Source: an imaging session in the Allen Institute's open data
# Serotonin axons in motor cortex are most active while the tongue reaches for water that has not yet come

A thirsty mouse waits as a water spout creeps towards its mouth. For the last two seconds or so the spout is close enough to touch but still dry, and the mouse licks at it. In the session described here, those two seconds were when the serotonin axons in its motor cortex came on. They stayed on for as long as the licking went unrewarded. When water arrived they lost most of their signal in under a second, although the mouse was now licking faster than before.

Serotonin neurons have been reported to burst on receiving a reward, but no such burst was visible here. The cortical neurons around the axons drew the same line: one group worked during dry licking, and a different group took over for drinking. All of this comes from one mouse on one day.

## The system and the experiment

Much of the cortex's serotonin comes from the dorsal raphe, a nucleus on the midline of the brainstem whose thin axons branch widely through the forebrain. Earlier recordings there found that most serotonin neurons fire steadily while a mouse waits for sucrose, then burst when it arrives (Li and colleagues, Nature Communications, 2016). In rats, such firing lasts until a delayed reward is delivered (reviewed in Molecular Neurobiology, 2012). In cats, a subgroup is strongly activated during mouth movements (Fornal and colleagues, Brain Research, 1996). Such recordings do not say what any one cortical area receives.

Here the axons and their target were watched together. In an eight-month-old male mouse, raphe serotonin neurons made a green calcium indicator directed to their axons, jGCaMP8s, and cortical neurons made a red one, jRGECO1a. A two-photon microscope imaged a half-millimetre square of primary motor cortex, 172 µm deep in layer 2/3, about 19 times a second for 37 minutes. It yielded 48 axon segments and 211 active cortical cells. Several segments may belong to one axon. Their calcium reports activity in the fibre, and is only an indirect guide to serotonin release.

The task was a brain–computer interface. Each trial began with a sound and with the spout out of reach. The fluorescence of one chosen cell, the conditioned neuron, then drove the spout forward. If the spout reached its goal within ten seconds, the next lick released water. Mice can learn within minutes to raise such a neuron's activity ("Functional reorganization of motor cortex connectivity during learning", bioRxiv preprint, 2026).

This mouse earned water on 196 of 208 trials. The task was made harder twice, near trials 30 and 64, and the spout's typical journey lengthened from 2.9 s to 7.3 s. Unless stated otherwise, responses below come from these slower trials. Axon signals are percentage increases over the quiet period early in the trial, and their exact size depends on how much background light is discounted.

## The axons come on with dry licking

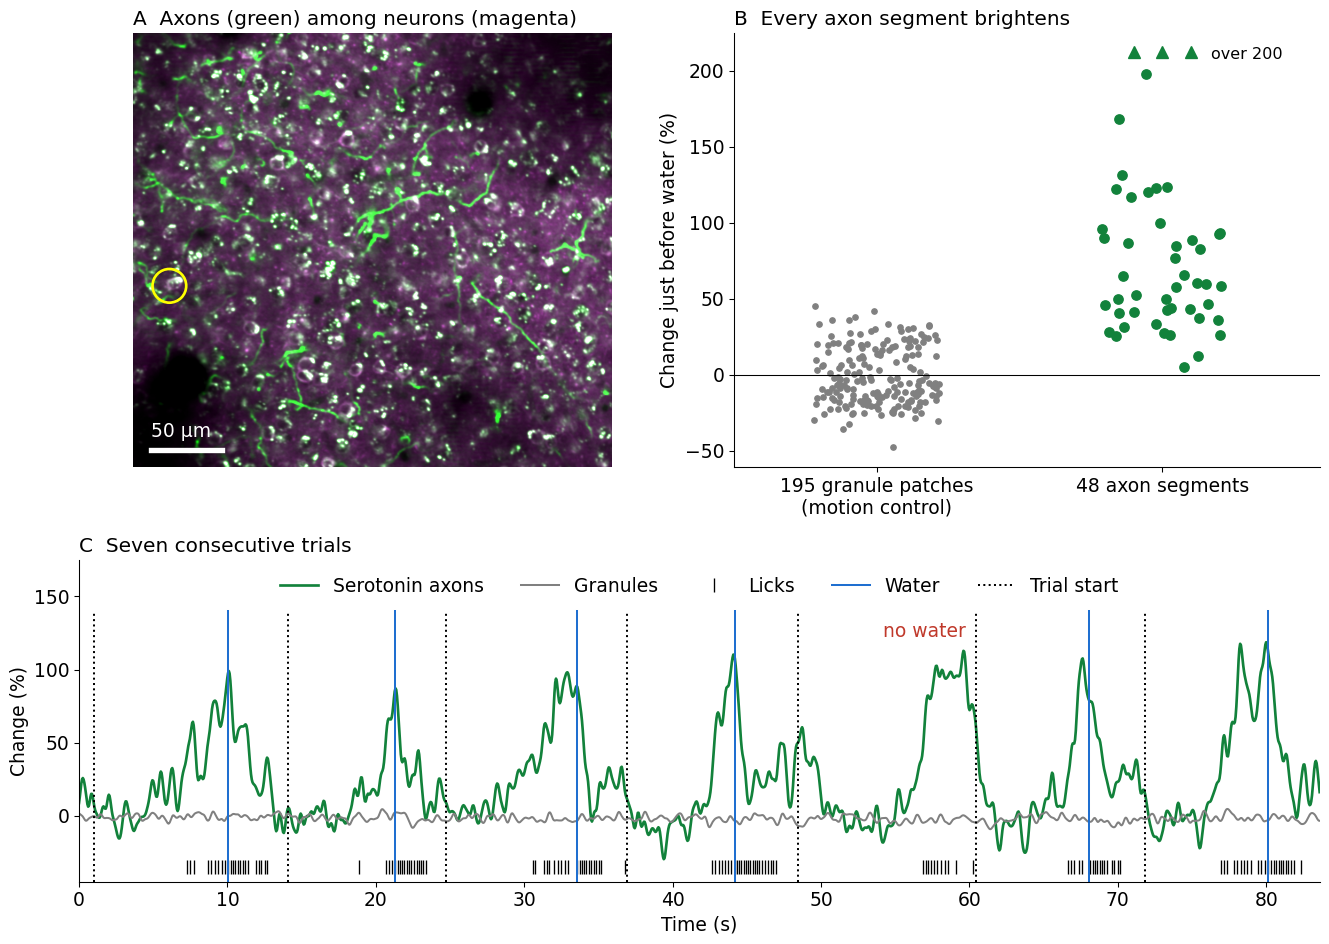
*Figure 1. A: part of the field. White specks are granules that glow in both colours, and the ring marks the conditioned neuron. B: axons and granules just before water. C: the pooled axon signal through seven trials, one of them failed.*

The axons barely responded to the start of a trial and stayed quiet through most of the spout's approach. The tongue first touched the spout a median of 1.8 s before water was delivered, and typically made seven or eight dry contacts. During this bout the axons brightened. Just before water their pooled signal stood 76% above baseline, and it was raised on 160 of 164 rewarded trials. All 48 segments rose, 47 of them significantly, by a median of 60%.

Brain movement is a serious rival explanation. The tissue shifted in depth during dry licking, with much the same time course as the axon signal, and a thin fibre can brighten just by moving into focus. But the field was also dotted with small fluorescent granules, which serve as inert markers. They behaved as moving objects should: of 195 granule patches, 82 brightened and the rest dimmed, and their pooled signal changed by only 1%. Allowing for the axons' own sensitivity to movement reduced their response from 76% to 72%. Movement distorts single segments, but it does not explain the common rise.

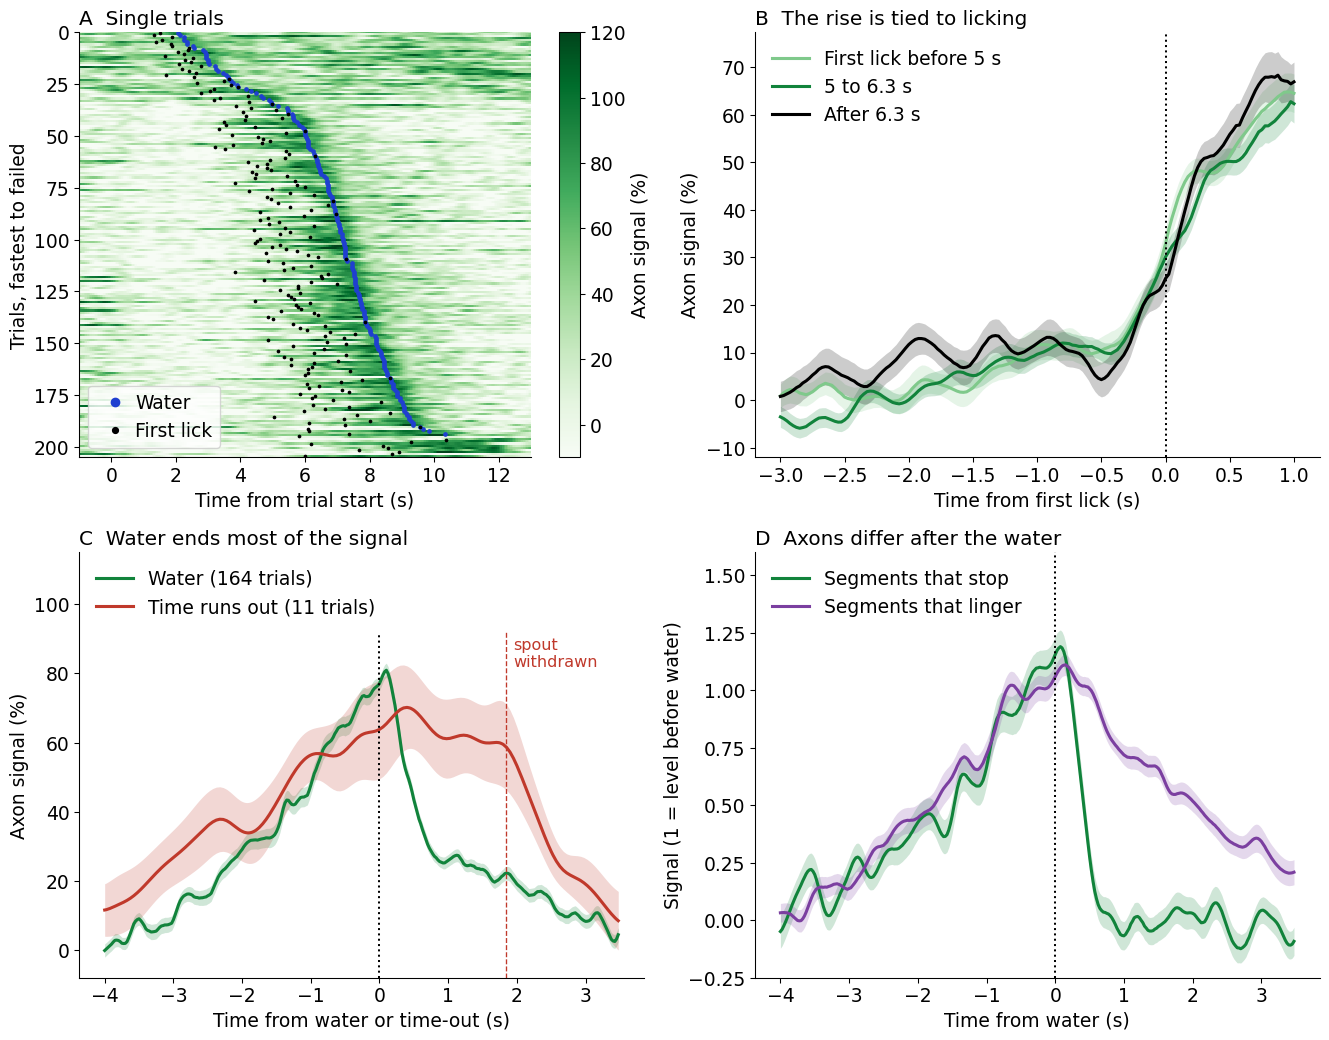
*Figure 2. A: the axon signal on single trials. B: the rise looks the same whether licking starts early or late. C: rewarded and failed trials. D: two sets of segments, chosen on half the trials and shown on the other half. Shading is the standard error.*

Averaged backwards from the reward, the signal looks like a smooth ramp of expectation. Aligned to the first lick, it is a step followed by a slower climb. The axons crept up to about 10% beforehand, then rose steeply from about a quarter of a second before the tongue made contact, passing the middle of the step as it touched. They reached 50% within half a second of that touch and levelled off at 83% after about two seconds. Time from the first lick predicted 67% of the signal's variance during the approach on held-out trials. Time from the start of the trial predicted 46%, and a rough estimate of the spout's position 55%.

Because the rise begins before contact, the touch of the spout on the tongue is unlikely to start it. Only contacts were recorded, so the tongue may already have been moving. A plausible source is input to the raphe that accompanies the decision to lick, or the movement itself.

## Water switches most of the signal off

The pooled signal peaked 0.1 s after water delivery and had completed half of its fall by 0.4 s. About a second into drinking it stood at 23%. No reward burst was visible: the small bump after the rewarded lick was no larger than that after a dry one. Meanwhile the rate of tongue contacts rose from 3.6 to 4.6 per second, so the axons were not counting licks.

Nor had they simply tired. Two to three seconds after the first lick, the signal was 83% if the spout was still dry and 24% if the mouse was drinking. When the rewarded lick came a little late after the spout's arrival, the fall came late by about the same amount.

Failed trials show what happens without water. On the 11 that could be measured, the axons stayed at 65% after the deadline had passed, and subsided only as the spout was withdrawn nearly two seconds later. On two of these trials the mouse was not licking the spout around the deadline, and the axons sat at baseline. On the other nine it was licking, and they stood between 50% and 112%. Two trials are few, but they suggest that a long wait alone is not enough to drive the axons.

Two readings fit. The axons may signal active pursuit of a reward that is expected and still missing. Or they may follow physical effort, since stretching the tongue to a distant spout is probably harder than lapping from a wet one. The axons were brighter on trials in which the brain was displaced further (rank correlation 0.75, or about 0.5 for equal amounts of licking), and displacement is plausibly a gauge of how hard the mouse strains. Yet the signal kept climbing as the spout came nearer and should have become easier to reach. This session cannot separate wanting from straining.

## Some axons stop at once and others linger

The segments agreed before the water and disagreed after it. About a second into drinking, 24 of the 48 kept less than a fifth of their response, while 15 kept more than half. The rest lay between, so this may be a continuum. The trait was stable: the ranking of segments on one half of the trials matched that on the other half with a correlation of 0.94, and it survived correction for movement.

The fast segments dropped to baseline in a little over half a second. The lingering ones faded over about three seconds, roughly as drinking wound down. They were scattered across the same small field.

One guess is that they come from different raphe neurons, some silenced by reward and some sustained by consumption. A duller possibility is that some fibres clear calcium more slowly than others. The lingering segments did tend to be the brighter ones (rank correlation 0.5), as expected if thick or indicator-rich fibres hold calcium for longer. Slow clearance could also hide a brief reward burst, but it cannot produce an abrupt fall. The tissue did spring back just as abruptly, yet even segments that this movement should have brightened went dim, so activity probably does drop.

## A harder task deepened the serotonin cycle

During the first 29 trials the spout came quickly and dry licking lasted only 0.7 s. The axons then rose by just 16% from early trial to water. In the block after the task was first made harder, dry licking lasted 2.1 s and the swing was 69%. It stayed at about 60–80% for the rest of the session.

Both ends of the cycle moved. Measured against the granules, the peak rose by 18% and the early-trial trough fell by 16%. The higher peak was accounted for by the longer licking: for bouts of equal length, easy and hard trials gave the same peak. Late in the session, when bouts shortened to 1.2 s, the peak fell most of the way back although the task was still hard. The lower trough is less secure, because it began to sink before the change, went on sinking, and may partly reflect fading of the indicator.

The peak therefore needs no special signal for difficulty. An input that builds for about two seconds during unrewarded licking will grow by itself whenever that licking lasts longer.

## The cortex divides the trial at the same two moments

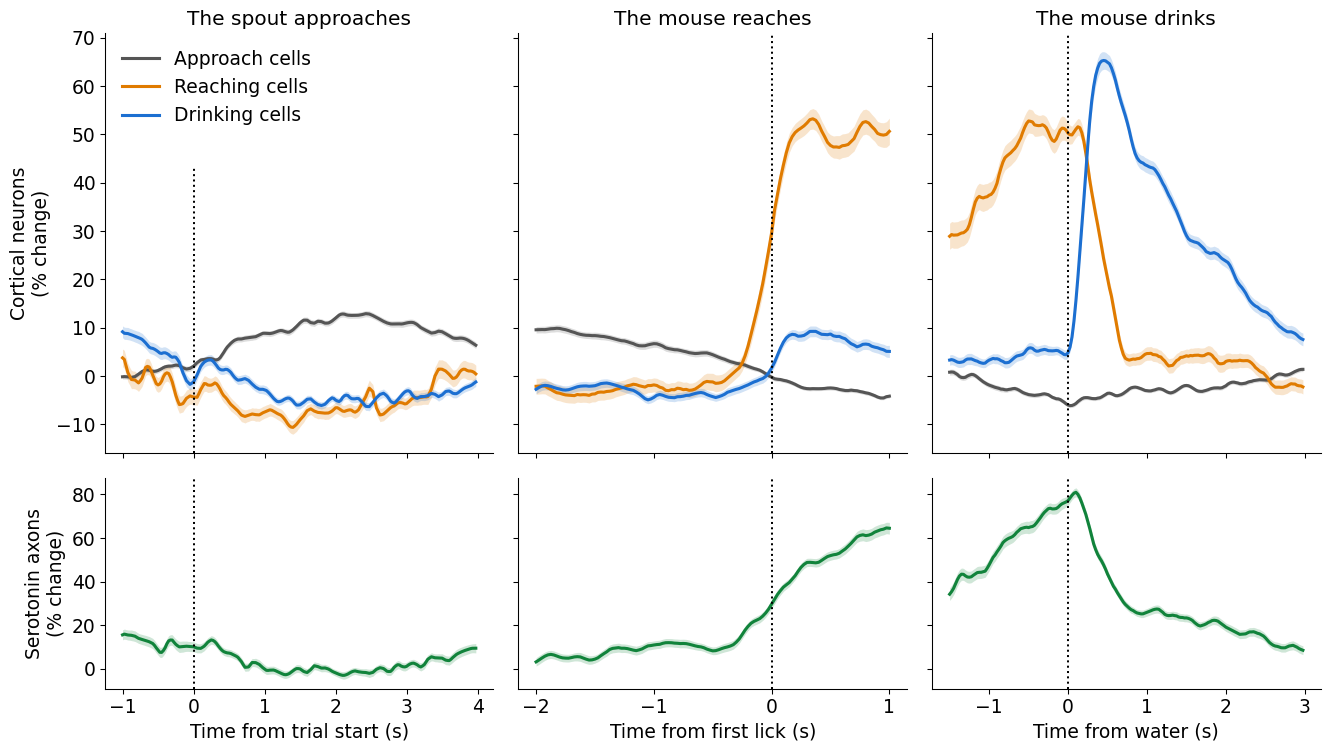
*Figure 3. Three groups of cortical cells (top) and the serotonin axons (bottom), aligned to trial start, first lick and water. Cortical signals are changes from each cell's median brightness.*

Large calcium events, here called bursts, were rare in the cortical cells. The median cell produced 1.4 per minute and had one on only 23% of trials. The busiest tenth of the cells supplied 28% of all bursts. Single spikes were probably missed, and silent cells are not counted.

Sparse as they were, 121 of the 211 cells preferred one phase of the trial and kept that preference on held-out trials. With activity shifted in time against behaviour, no more than two did. They formed three groups.

Sixty-three approach cells were active in the first seconds, while the spout was travelling and the axons were quiet. They produced about 3 bursts per minute then, and only 0.2 during dry licking.

Nineteen reaching cells came on with the first lick. Their rate rose from 0.2 to about 7 bursts per minute, then fell to about 1 once water came. On failed trials they kept going past the deadline, as the axons did.

Thirty-nine drinking cells did the reverse, jumping from about 1 burst per minute during dry licking to about 10 after water. They peaked about half a second after delivery. At the deadline of failed trials they stayed near 1. They could be responding to the water itself or to the different mouth movements that drinking requires.

The groups were intermingled. A cell's nearest classified neighbour belonged to the same group 39% of the time, against 40% expected by chance. Opposite responses in neighbouring cells, with brief bursts confined to one phase, are hard to explain by a shared background glow.

The reaching cells were the cortical counterpart of the serotonin input. Their average followed the axon signal with a correlation of 0.83, much of it expected of cells picked for being active in the same phase. After allowing for the length and rate of licking, trials with stronger reaching cells had only slightly stronger axons (about 0.3), and little of that link remained once brain displacement was allowed for too. Neither clearly led the other, though two different indicators cannot resolve small delays.

Serotonin acts mostly through slow receptors, so it is unlikely to be what switches these cells on. More probably both follow a common command, or frontal cortex helps to drive the raphe. Serotonin could still contribute to keeping the approach cells quiet, but those cells were already fading before the axons' steep rise.

## The conditioned neuron became more active, with no clear serotonin response

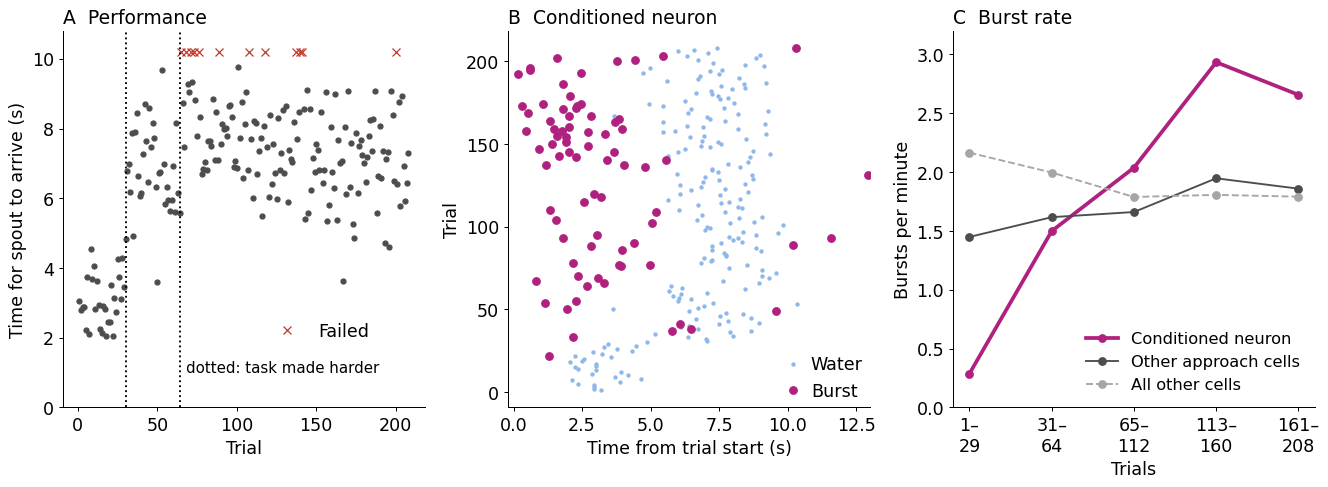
*Figure 4. A: the spout's travel time. B: every burst of the conditioned neuron. C: its burst rate compared with other cells.*

The conditioned neuron was an approach cell. Of its 78 bursts, 66 fell in the first five seconds of a trial, a period that made up just under half of the recording. It burst only once in the first 29 trials. Its rate then climbed from that 0.3 per minute to 1.5, and reached 2.7 in the last 48 trials. The other cells as a whole slipped from 2.2 to 1.8, though the approach cells among them edged up from 1.5 to 1.9.

This looks like learning, with reservations. Five other cells gained more. Part of the early increase may have come simply from longer trials, which give an approach cell more time to fire. Within the slow trials alone, the rise in burst count was statistically marginal. The neuron's average early-trial response, a more sensitive measure, did grow over that period, from 3% to 10% (p = 0.007), while that of the median approach cell did not change.

The serotonin axons took no clear notice of these bursts. After one they rose by about 2%, no more than chance for that point in the trial. The size of their peak on one trial did not predict the neuron's response on the next (correlation −0.04), nor did it reliably predict the next trial's speed.

Timing also constrains any teaching role. The neuron's typical burst came 2.5 s into the trial, and the axons peaked about five seconds later, when the water came. For either serotonin or the reward to reinforce that burst, the synapses involved would have to hold a trace of it for several seconds.

## Most rewards needed no burst

The conditioned neuron did control the spout, whose drive followed the cell's fluorescence by about 0.1 s. But, as is usual in this task, the threshold for movement lay within the cell's resting fluctuations, and the signal exceeded it 62% of the time. Of the 196 rewards, 137 came with no detectable burst during the approach. At the hardest setting, trials without a burst succeeded 82 times out of 89, and trials with one 50 times out of 55. With a burst the typical journey took 7.3 s, and without one 7.7 s.

Performance did improve at that setting, from 8.1 s to 7.1 s. Yet the resting level of the control signal drifted up by 8% over the same period, which would speed the spout by itself. The improvement cannot safely be credited to learning.

The spout was probably carried along mostly by small events, background fluorescence and measurement noise. For the mouse, the day may have been largely a matter of waiting for a reward that nearly always came. Serotonin axons might behave differently when success depends sharply on the neuron, or when reward is a surprise.

## What this suggests

In this patch of motor cortex, serotonin input was lowest during the early wait, highest during unrewarded reaching, and in between during drinking. That pattern fits a role in persistent action, though it also resembles the raphe firing seen while animals wait at a spout for an imminent reward. Stimulating raphe serotonin neurons does make mice try for longer at a foraging site before giving up (Lottem and colleagues, Nature Communications, 2018). The evidence is mixed, however: in another study, inhibiting them shortened waiting but left repeated lever pressing unchanged (Frontiers in Neuroscience, 2024).

Nothing was manipulated in these axons, and no measure of pupil or posture was available, so a surge of arousal that accompanies reaching remains a possible cause. Two simple experiments would narrow the choice. A dry spout placed within easy reach would give expectation with little strain. A wet spout at the limit of the tongue would give strain with reward.

